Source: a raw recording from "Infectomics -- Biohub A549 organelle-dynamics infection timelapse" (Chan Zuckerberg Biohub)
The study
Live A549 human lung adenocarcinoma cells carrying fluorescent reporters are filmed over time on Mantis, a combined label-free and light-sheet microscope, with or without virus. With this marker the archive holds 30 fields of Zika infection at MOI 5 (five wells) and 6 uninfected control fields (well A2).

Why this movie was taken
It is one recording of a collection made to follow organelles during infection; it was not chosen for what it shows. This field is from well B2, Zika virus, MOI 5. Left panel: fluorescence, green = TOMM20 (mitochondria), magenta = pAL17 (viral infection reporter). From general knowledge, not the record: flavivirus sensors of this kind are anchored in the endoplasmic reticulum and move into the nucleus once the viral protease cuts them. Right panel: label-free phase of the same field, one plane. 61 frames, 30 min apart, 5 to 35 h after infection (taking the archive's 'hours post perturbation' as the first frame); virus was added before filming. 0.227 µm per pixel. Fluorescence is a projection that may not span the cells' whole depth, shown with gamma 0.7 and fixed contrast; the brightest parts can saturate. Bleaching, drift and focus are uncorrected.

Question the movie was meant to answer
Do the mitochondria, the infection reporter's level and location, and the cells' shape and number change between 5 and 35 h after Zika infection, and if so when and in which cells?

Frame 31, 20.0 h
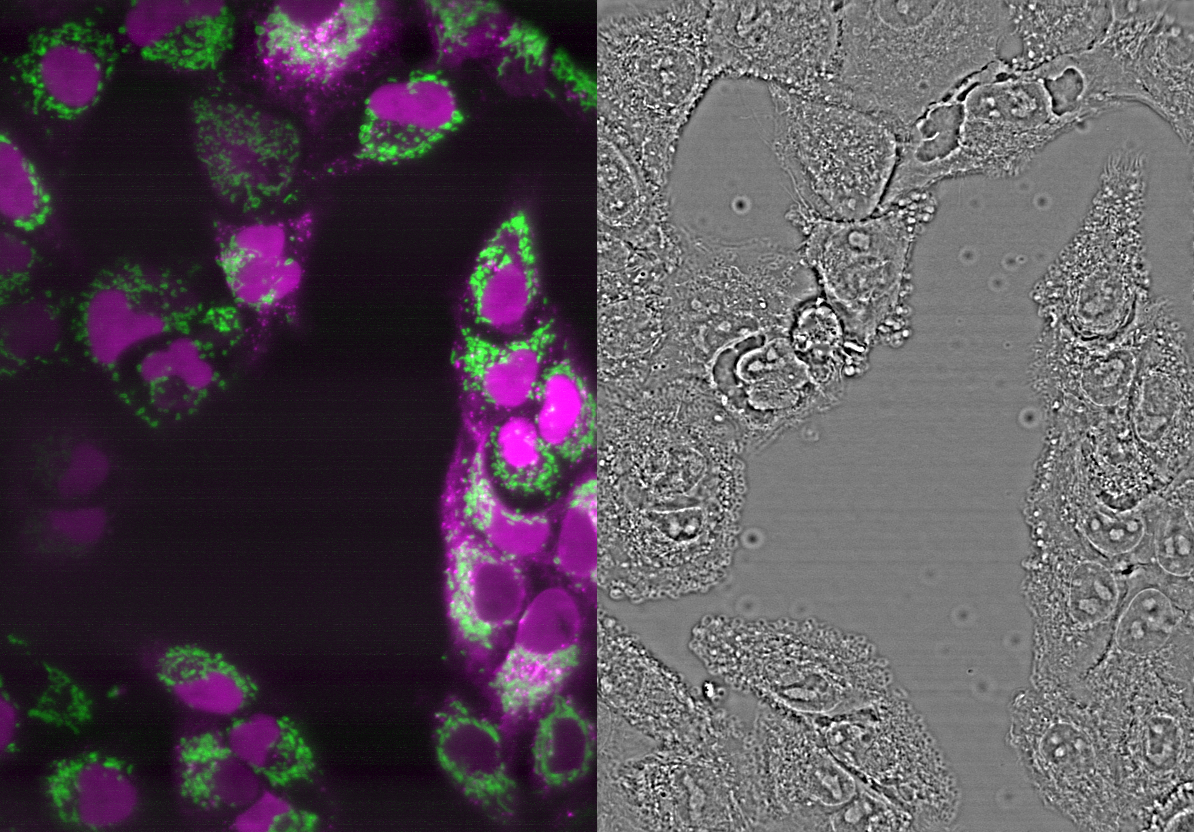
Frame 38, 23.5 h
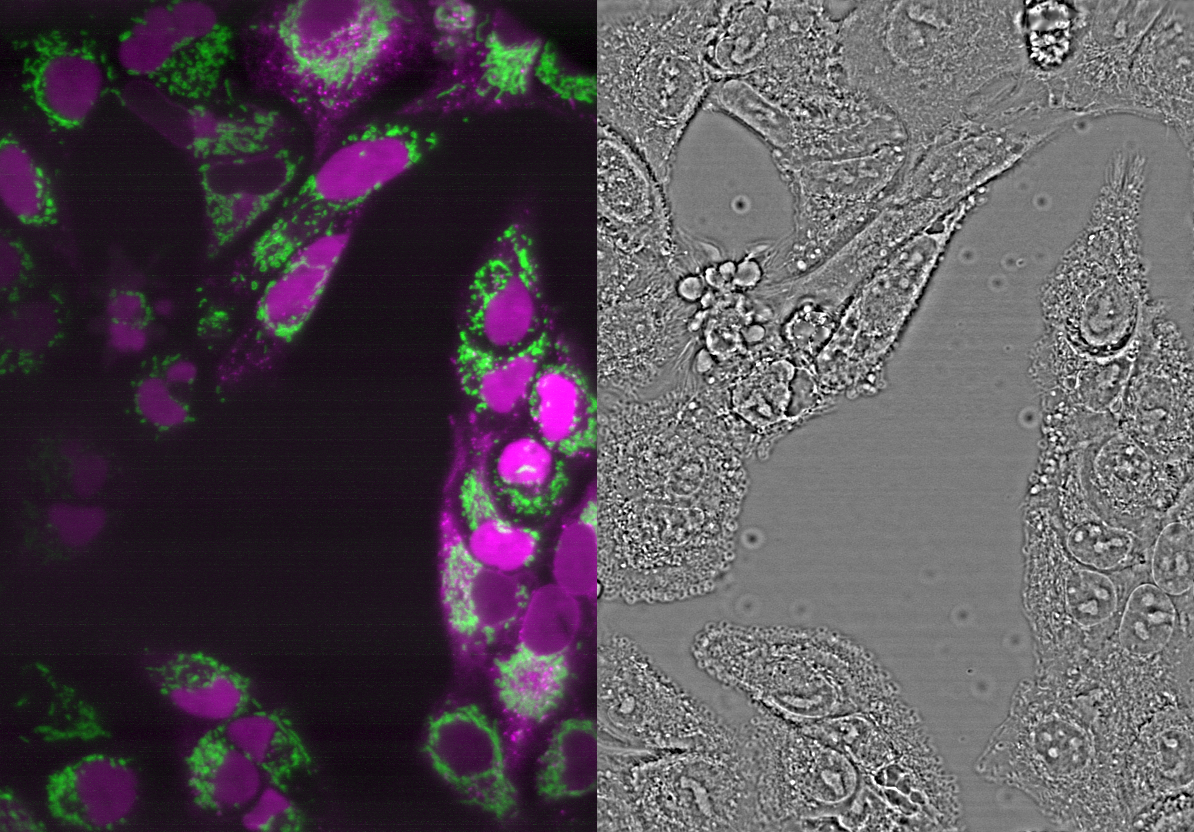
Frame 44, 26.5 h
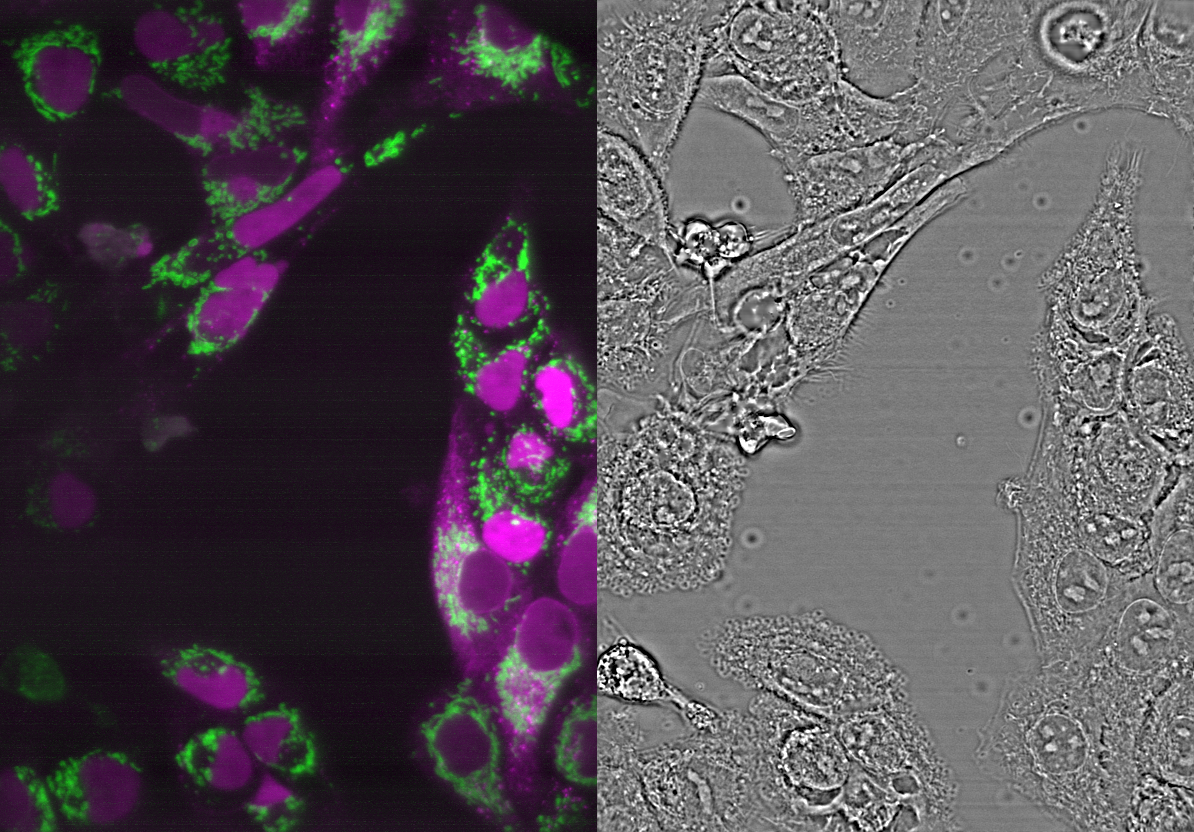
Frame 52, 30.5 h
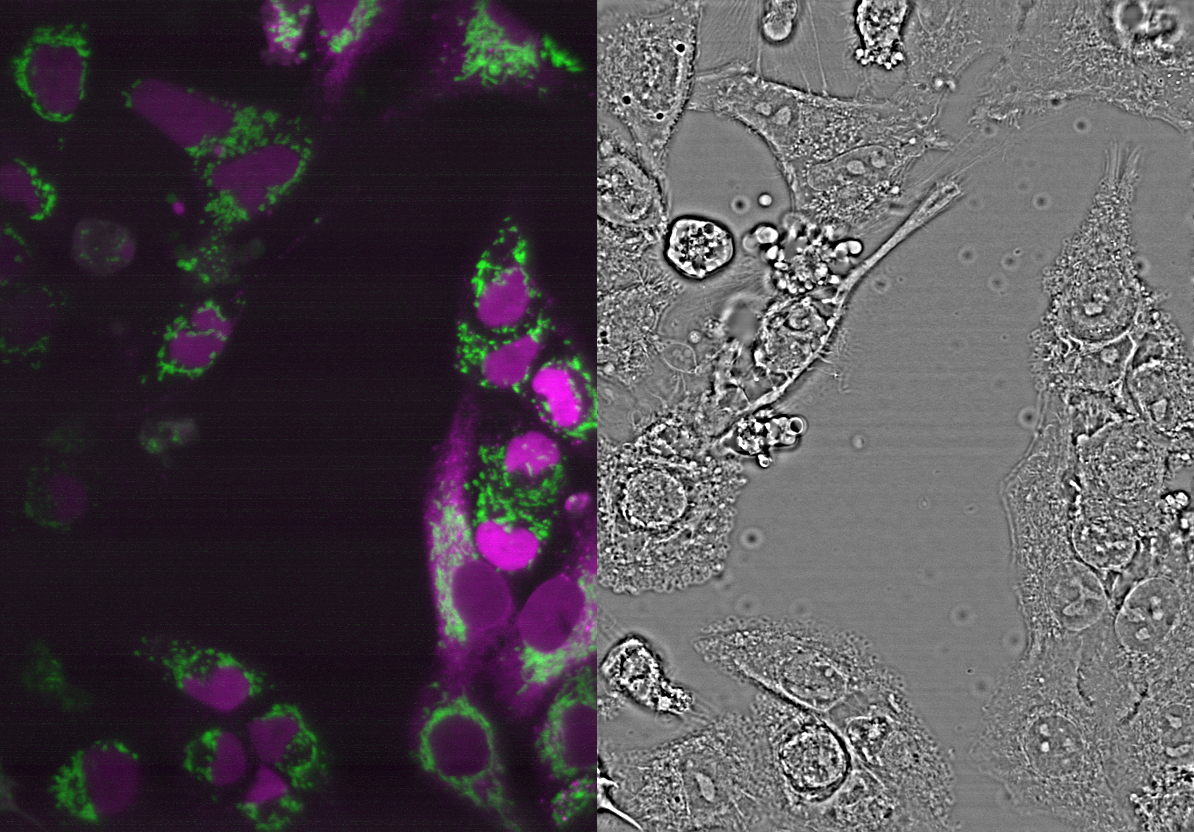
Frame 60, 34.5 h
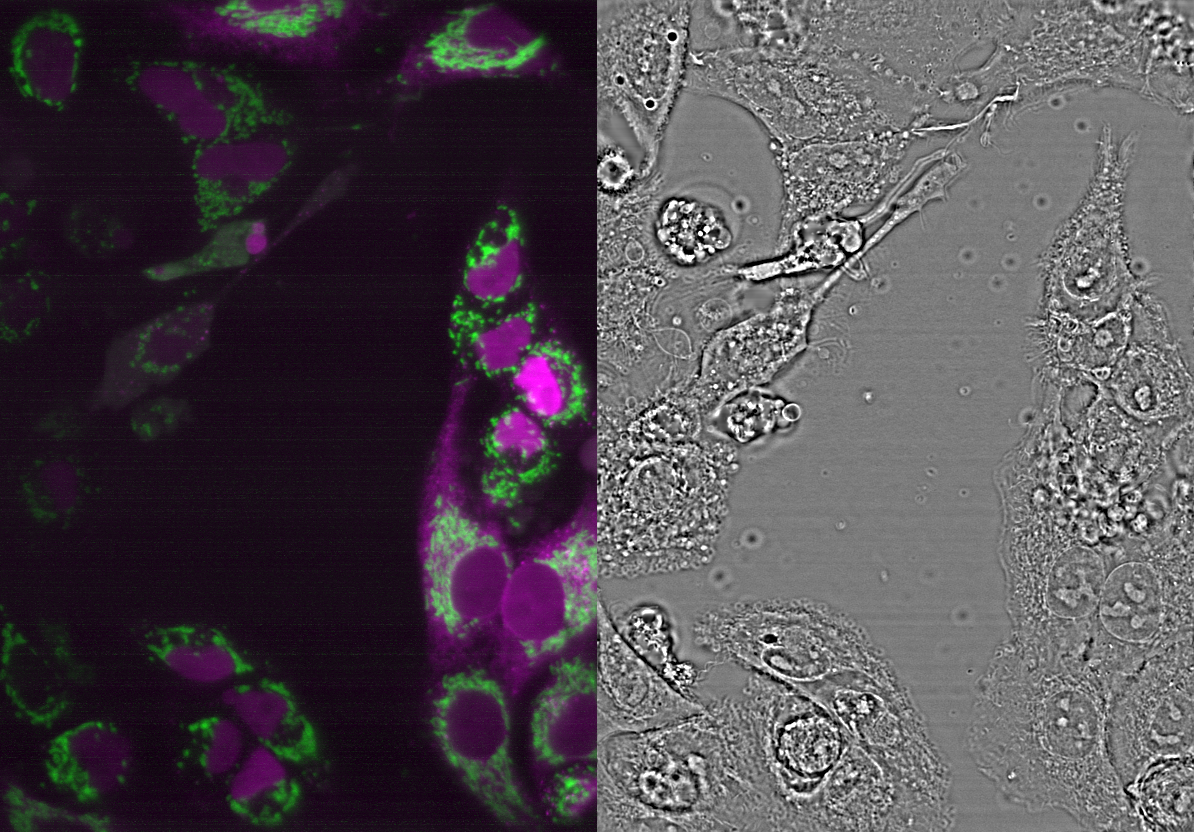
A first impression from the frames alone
Mitochondria-free juxtanuclear compartment forms after reporter release and deforms the nucleus. Seen: from about 20-22 h the top cell's TOMM20 mitochondria ring a clearing on one side of the nucleus, and the ring persists to 35 h. The first candidate later has a dark zone between its nucleus and an outer ring of mitochondria. The lower cell's nucleus is pressed into a crescent before it dies at 34.5 h. Known: flaviviruses including Zika build juxtanuclear ER-derived replication compartments that can indent nuclei. Inference: these clearings may be viral factories seen as organelle exclusion, giving a label-free readout of maturation some hours after reporter release. Vacuoles, a rounded centrosomal zone or cell overlap remain possible, and the three cells need not share one cause.

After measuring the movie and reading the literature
Some Zika-infected cells clear mitochondria beside the nucleus
In 17 of 36 Zika-infected lung cells scored late in infection, and in none of 26 uninfected cell images, mitochondria ringed a grainy zone beside the nucleus; this resembles the viral replication compartment others have described, but what fills the zone was not stained.

What is missing comes first. No ER, viral RNA or viral protein was stained, so the content of the clearings is inferred. Nuclear bending did not exceed controls: fitted concavity was smaller in released than control cells (0.68 v 1.14 µm), because dim control nuclei were outlined badly; the test failed and supports nothing. Unreleased Zika cells were not in the label-hidden score.

What is seen is a ring of mitochondria enclosing a zone beside the nucleus in 17 of 36 released Zika cells and 0 of 26 control crops. Without the movie that prompted the idea it is 11 of 25. It varies by well: B3 6/7, A4 4/8, B4 1/10. Blinding was partial, I chose the cells, and the controls are about 20 distinct cells from one well, so this shows association, not a rate.

Of the three named cells, two have a clearing and a different one has a clear indentation. The first releasing cell has concentric mitochondrial arcs around a dark zone from about 21-23 h. The top cell has a smaller, partly crossed clearing and an undeformed nucleus. The lower cell's nucleus goes from smooth at 25-27 h to indented at 33 h (0.23 to 1.14 µm), but it faces mitochondria shared with a neighbour, so crowding is a serious rival. Two B3 cells develop ring and bend together over hours; in ten tracked cells picked for visible structure, four reached 1 µm concavity at the printed late times. "Forms and deforms the nucleus" therefore fits some cells, and cause is untested.

Other measures are mixed. Mitochondrial signal near the nucleus was lower in released cells (0.78 v 0.87 of peak in controls, p 0.013), but peak distance did not differ. Reporter haze fills the zone in a few cells, yet on average its excess was near chance (21/36). Phase shows a granular interior, unlike a fluid vacuole. The incomplete-depth projection could hide mitochondria, but identically processed controls scored none.

A Zika replication compartment remains the best explanation (about 75%), because the nearest paper describes a juxtanuclear ER viroplasm, mature in 79% of cells at 24 h, with a bean-like nucleus (PMC8699624), and asymmetric clusters are known in A549 (PMC13288479). Left as possibly new is the live mitochondrial rim; West Nile virus in A549 is reported to condense mitochondria with the cluster instead. The proposed readout of maturation after release was not established: 19 of 36 released cells lacked a scored ring, and release times were not measured reliably.

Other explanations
1. Ordinary centrosome/Golgi zone, enlarged in rounding cells (about 10%). For: controls and unreleased cells can have mitochondria-poor, reporter-rich juxtanuclear patches. Against: 0/26 ring-enclosed in control crops. Not exclusive: the published viroplasm forms around the centrosome.
2. Fragmentation or loss of mitochondria in dying cells (about 6%). For: lower mitochondrial fill. Against: a ring lasting 12 h or more in the first cell.
3. Cell overlap or crowding (about 5% overall; about 35% for the lower cell, which shares an outline with its neighbour in phase). Against in general: less crowded B3 cells show rings.
4. Fluid vacuole or swollen lysosome (about 2%). Against: granular phase interior.
5. Projection, selection or processing (about 2%). The fluorescence is a projection of incomplete depth, so mitochondria above or below could be missed or a dome shown as a ring. Against: controls processed identically scored 0/26, and neighbours in one frame differ. Gamma and 30-min sampling do not make rings. My choice of cells and frames can inflate the rate; a well effect cannot be excluded.

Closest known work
PMC8699624 (passages read) is the nearest. Zika in SNB19 cells: ER condenses into a compact, mostly toroidal viroplasm beside the nucleus (mature in 23% of cells at 12 h, 79% at 24 h), nucleus typically distorted into a concave bean. Same: place, timing, nuclear shape. Differs: ER and viral stains; the passages found do not describe mitochondria.
PMC13288479 (passages read): WNV and Zika in A549; asymmetric replication vesicles at the MTOC in a vimentin cage by 30 h; in WNV-infected cells most mitochondria condense and colocalise with them. Differs: here mitochondria mainly rim the zone, some inside; their mitochondrial panel is WNV, fixed.
PMC10754076 (passages read): live Zika ER clusters merge into perinuclear main compartments. Differs: ER marker.
PMC13517270 (passages read): NS3 drives a similar compartment; no match for mitochondria.
PMC11578589 (passages read): perinuclear cage-like compartment, citing Cortese 2017 (not opened).
PMC11166935 (abstract only): label-free organelle remodelling in SARS-CoV-2.
Left as new: only the live TOMM20 rim in Zika-infected A549 cells, and its identity is untested.

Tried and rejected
Inscribed radius (1.49, 0.99, 1.28 µm) and large-hole area: contaminated by gaps between cells. Mitochondrial peak distance: no difference. Nuclear solidity (0.956 released, 0.966 unreleased, 0.952 control; p 0.21, 0.33) and concavity: no excess in released cells; control outlines unreliable, so no claim. Release timing: early tracks merged nucleus with bright cytoplasm (areas over 200 µm², false concavity), so the delay to the clearing was not measured. Not run within the call limit: label-hidden scoring of unreleased Zika cells, hand-traced control nuclei, other control wells (none exist). A check phase row was mis-scaled and redone; checks failed and were rerun as a check.

